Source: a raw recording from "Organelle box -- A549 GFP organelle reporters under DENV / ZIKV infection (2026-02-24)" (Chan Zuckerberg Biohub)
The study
Live A549 human lung adenocarcinoma cells, each well carrying one GFP-tagged organelle marker, were imaged in 3D every 6 h on a spinning-disk confocal, either uninfected (two replicate wells) or infected with dengue or Zika virus.

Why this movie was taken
It is one of 17 uninfected control fields (wells A2 and B2) for this marker, filmed for comparison with 9 dengue and 9 Zika fields; this one is from well B2. The collection records organelles over time with and without virus; nobody chose this field for what it shows. Two grey panels show the same field. Left: GFP-tagged TOMM70, marking the mitochondrial outer membrane, as a maximum projection that may not span the whole cell depth (gamma 0.7; the brightest parts can saturate). Right: label-free phase, one plane. There is no nuclear or infection channel. Scale 0.352 µm per pixel. Only 4 frames, at 0, 6, 12 and 18 h after the first frame, so cells can move, divide or detach unseen in between. Contrast is fixed; bleaching, drift and focus are not corrected. Fields of one well may overlap and are not independent replicates.

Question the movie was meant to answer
Without virus, how do the cells and the distribution, shape and brightness of their TOMM70 signal compare across 18 h, and does anything change?

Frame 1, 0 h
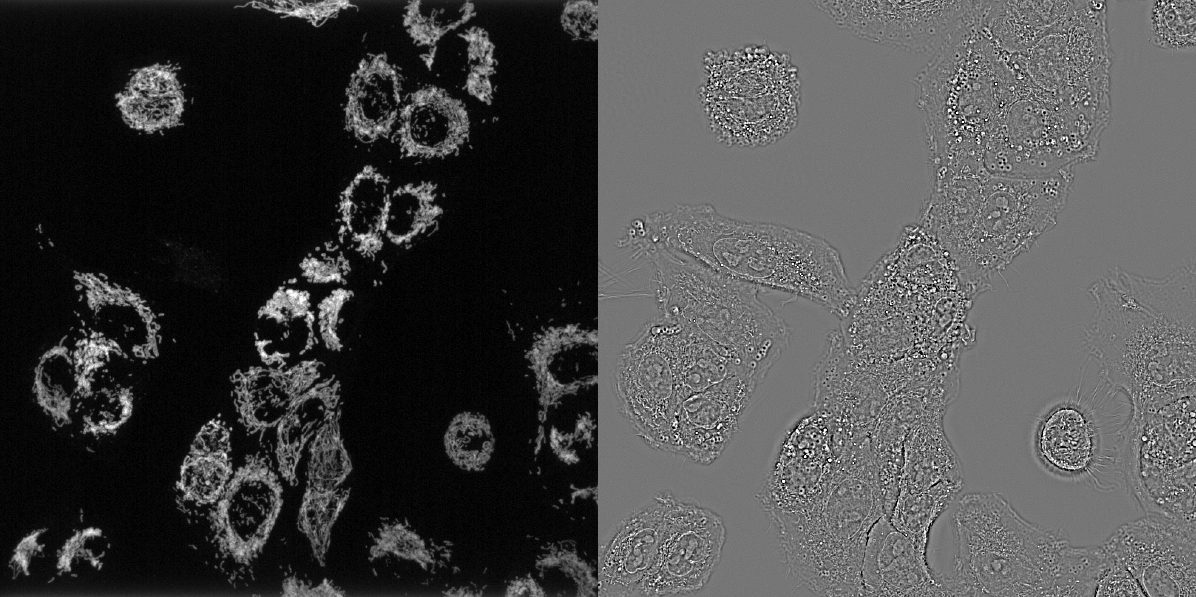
A549 cells, an epithelial-like lung tumour line, are growing in spread islands with open substrate between them. GFP-TOMM70 labels the mitochondrial outer membrane, where TOMM70 receives chaperone-bound precursor proteins for import and, in other work, helps MAVS pass on antiviral signals. Fusion by mitofusins and OPA1, fission by DRP1, and transport along microtubules set the network's shape. Dengue and Zika reportedly shift that balance, so this uninfected field shows how far it varies without virus.

At the start the cells already differ widely. Most gather their mitochondria around the nucleus, which is left as a dark oval, with only scattered short pieces toward the thin margins. Spindle-shaped cells low in the central island hold long filaments aligned with the cell axis, while cells higher up pack theirs into dense, bright clumps beside the nucleus. Crowding and thickness probably add to that brightness in a projection. One elongated cell atop the left island is well spread in phase yet almost without TOMM70 signal, so it probably expresses little tagged protein rather than lacking mitochondria. A compact round cell near the right-hand island is ringed by fine radiating fibres, fitting rounding before mitosis, loosening or incomplete spreading; one frame cannot decide.

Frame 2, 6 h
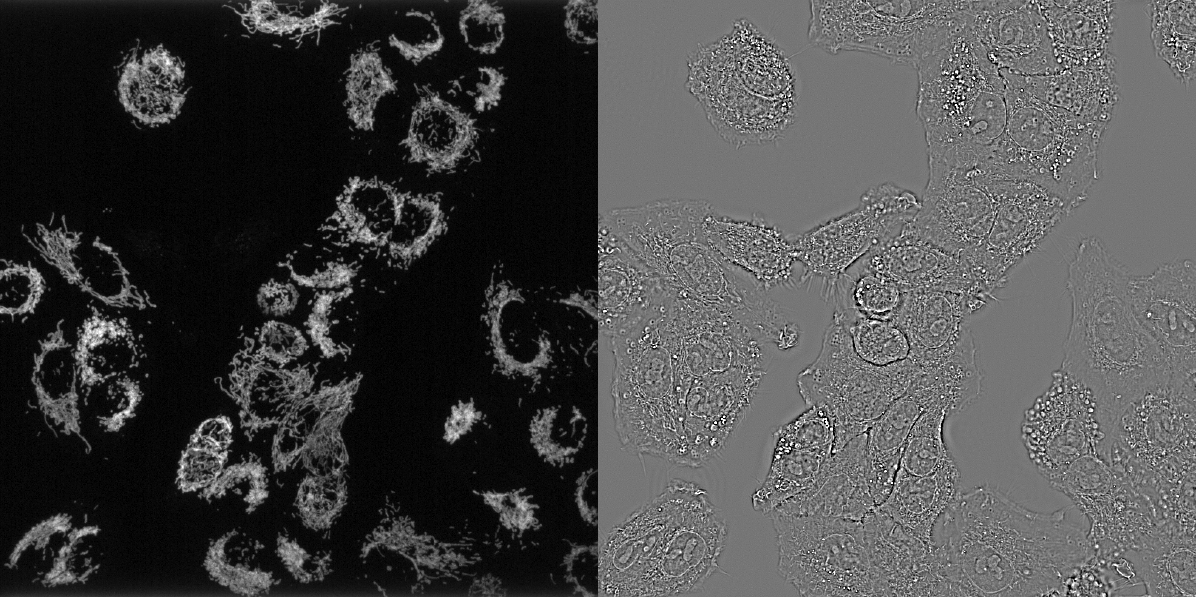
Over six hours the uninfected cells kept spreading, crawling and probably dividing, so that cell cover rose from about 59% to 72% of the field, while TOMM70 signal per mitochondrial area stayed nearly level and the mix of network shapes persisted. Where one nearly unlabelled cell lay, two narrow cells now meet at a thin junction, each with only a faint TOMM70 haze, and together they bridge the left and central islands. They are probably its daughters, which supports inherited low expression of the tagged protein. In the central island, a touching pair of compact round cells has appeared beside the former bright clumps, with mitochondria scattered through each cell and dimmer than in the clumped neighbour. They may be recent daughters, though neither mitosis nor cytokinesis was caught.

The round, fibre-ringed cell is gone. A granular cell with a small mitochondrial cluster now adjoins the right-hand island nearby, so it may have spread or divided, but its fate is untraceable.

Atop the left island, a cell that already held some filaments has shifted outward and stretched, and its longest mitochondria now run along its axis. Its left-hand neighbour has also drawn filaments into a tapering tail, whereas the two cells beside that one keep shorter, clumped mitochondria. Microtubule-guided transport as cells elongate could explain this, perhaps with a shift toward fusion; the difference follows cell shape rather than spreading through the island.

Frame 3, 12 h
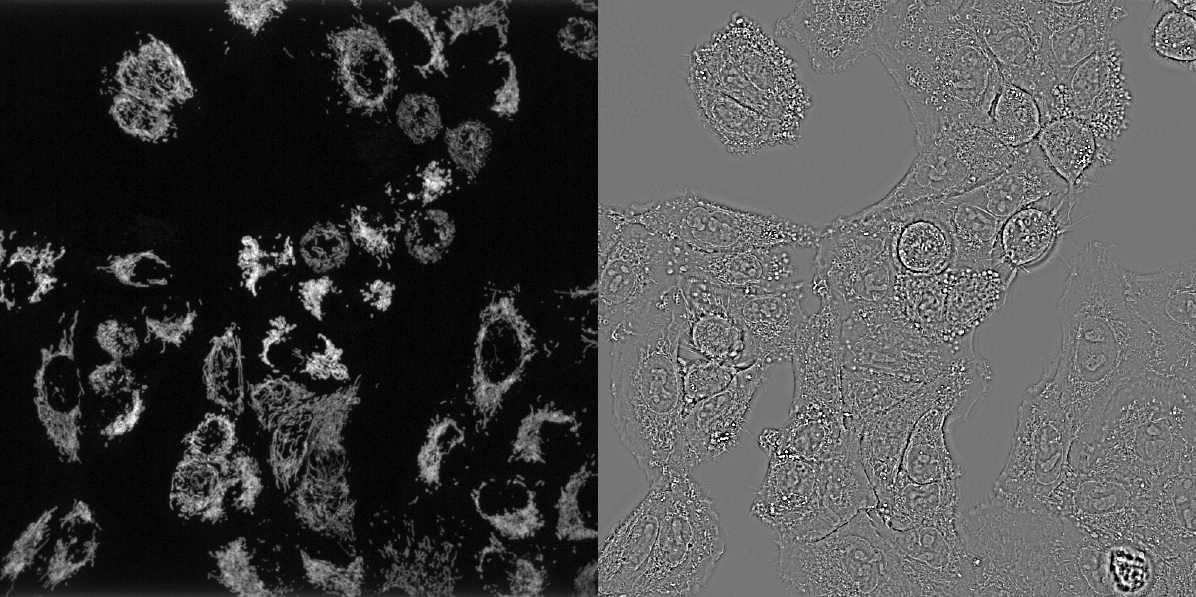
More of the uninfected cells are now rounded for division or just leaving it. Around seven round, refractile cells are scattered over the islands and upper edge, where the previous frame had one obvious pair. Their mitochondria are dispersed through the cell, as short pieces in some but as fine interlaced threads in a touching pair in the upper central island. This fits mitosis or recent exit: CDK1-driven DRP1 fission fragments the network before inheritance, and fusion is reported to rebuild it from anaphase on (PMC10378656). Five of the seven are also clearly dimmer than the flat cells, but a tall rounded cell spreads its mitochondria through a depth the projection may not fully cover, so this need not mean less TOMM70. In the left island, a round pair joined by a thin TOMM70-positive neck has replaced the upper clumped cell, probably daughters in late cytokinesis; the lower neighbour keeps its crescent.

The isolated cell above that island is not a new division. Its network was already split into two lobes by a cleft at 0 h; it has now spread over nearly half as much area again, which makes its nuclear compartments plainer. It was probably a daughter pair or a multinucleate cell from the start.

One nearly unlabelled cell still lies atop the left island and another now sits at the edge of the upper central island, consistent with the faint pair having separated.

Low in the central island, spindle cells retain long aligned filaments while cells above pack bright clumps, so these differences persist. The left and central islands, bridged before only by the faint pair, now join more broadly. A dark, shrunken body lies against the nucleus of a flat cell in the right-hand island, probably a dying cell or debris.

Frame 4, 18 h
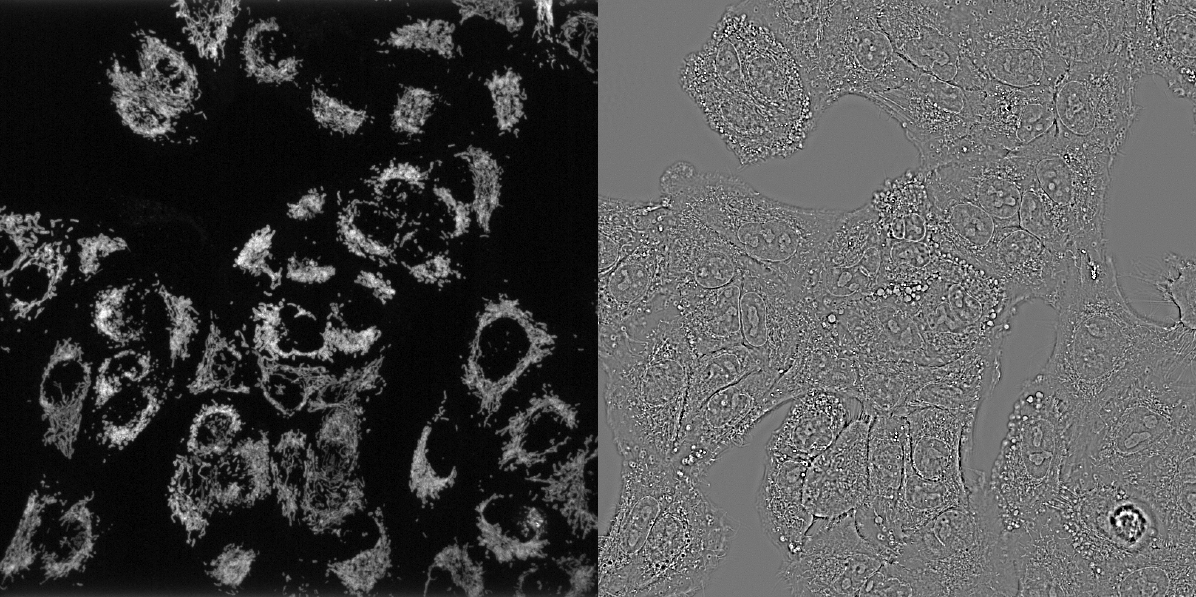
The uninfected cells that were rounded six hours earlier have gone back to interphase form. No clearly round cell remains, and where the central island's round cells lay, phase shows a crowd of flat cells with distinct nuclei. Their mitochondria, dispersed and dim at 12 h, are now denser crescents and rings beside the nuclei, as bright as in the rest of the field. This fits daughters respreading while microtubules regather mitochondria; the brightening probably reflects packing, and flat cells lying better within the projected depth, more than new TOMM70. The left island's round pair has likewise given way to flat, nucleated cells with perinuclear crescents, supporting completed cytokinesis, though six-hour gaps prevent exact pairing of daughters.

The isolated, lobed cell has spread further and now touches the island beside it. Its lobes still share one outline, so whether it is a pair of cells or one multinucleate cell stays open.

The dark body persists, apparently lying over or inside a living cell whose mitochondria curve around it. Bright TOMM70 specks now coincide with the body, reaching the display ceiling in places. They could be collapsed mitochondria of a dead cell, or the living cell's own mitochondria seen over it.

Long filaments low in the central island, dense clumps above and the faintly labelled cells all persist. Cell cover has reached about 86% of the field, from 59% at the start, and mitochondrial area has grown in step while TOMM70 signal per cell area changed by about a tenth without a steady direction. Division and crowding therefore reshape individual networks, but I see no field-wide fragmentation, clustering or brightness trend, a variable baseline for the virus wells.

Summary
TOMM70 sits on the mitochondrial outer membrane, so its GFP tag traces a network shaped by fusion, fission and microtubule transport. At 0 h the uninfected A549 cells grew as separate islands and already differed: most ringed the nucleus with mitochondria, low central cells held long filaments, and cells above them packed bright clumps. By 6 h cells had spread and moved, two cells of the left island had stretched with their mitochondria aligned along them, and two round cells had appeared in the central island. At 12 h about seven round cells were present with dispersed and mostly dimmer mitochondria, short in some and threadlike in others, fitting mitosis or recent exit, with DRP1-driven fission the known mechanism. By 18 h no clearly round cell remained; flat, nucleated cells with perinuclear crescents occupied their sites, probably respread daughters. Cell cover rose from about 59% to 86% of the field and the islands merged. Division is inferred from before-and-after states, as no complete division was caught.

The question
Mostly answered for this field. Individual mitochondrial networks change with division, spreading and crowding, clearest between 12 and 18 h, while the field keeps the same mix of filaments, clumps and perinuclear crescents in all four frames. Mitochondrial area rose from about 15% to 23% of the field, in step with cell cover, and TOMM70 signal per cell area stayed within about a tenth without a steady trend. I see no field-wide fragmentation or collapse, although mitochondrial length could not be measured reliably in the crowded networks. Local brightness probably follows cell thickness and mitochondrial packing, and possibly expression; saturation is negligible here, about 0.1% of mitochondrial area or less, but rounded cells may look dim partly because the projection misses some of their depth. Two other uninfected fields, one from this well and one from the other, also filled in over 18 h but held only about one to three round cells per frame, so the seven at 12 h are a local cluster, not a shared mitotic wave. Most cells cannot be tracked across six-hour gaps, and one field cannot represent the wells. Rounding goes with dispersed mitochondria even without virus, so virus comparisons should account for mitotic stage and density.

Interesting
1. A few spread cells stay almost without TOMM70 signal (0–18 h), including the probable daughters at 6 h, which by 12 h seem to have separated, both still faint. Inherited low or silenced transgene expression is likely (moderate confidence). MitoTracker or TOMM20 staining with lineage tracking would separate this from true mitochondrial scarcity.

2. Several granule-rich cells carry compact mitochondrial clusters: in the upper central island (0 and 12 h) and beside the right-hand island (6 h). The isolated cell, two-lobed from 0 h, is granular yet keeps an extended network, so the link is loose (low confidence). The granules could be lipid droplets, lamellar bodies or endosomes, and might exclude or recruit mitochondria. BODIPY, LAMP1 and ABCA3 labelling could identify them.

3. The dark body in the right-hand island (12 and 18 h) lies over or within a flat cell at 18 h, where bright TOMM70 specks coincide with it. It could be an apoptotic corpse with collapsed mitochondria being engulfed, which epithelial cells are known to do (PMC5712531), or surface debris with the flat cell's own mitochondria beneath (low confidence). Z-stacks, a membrane dye, a caspase reporter and a pH-sensitive dye, imaged every few minutes, would decide.

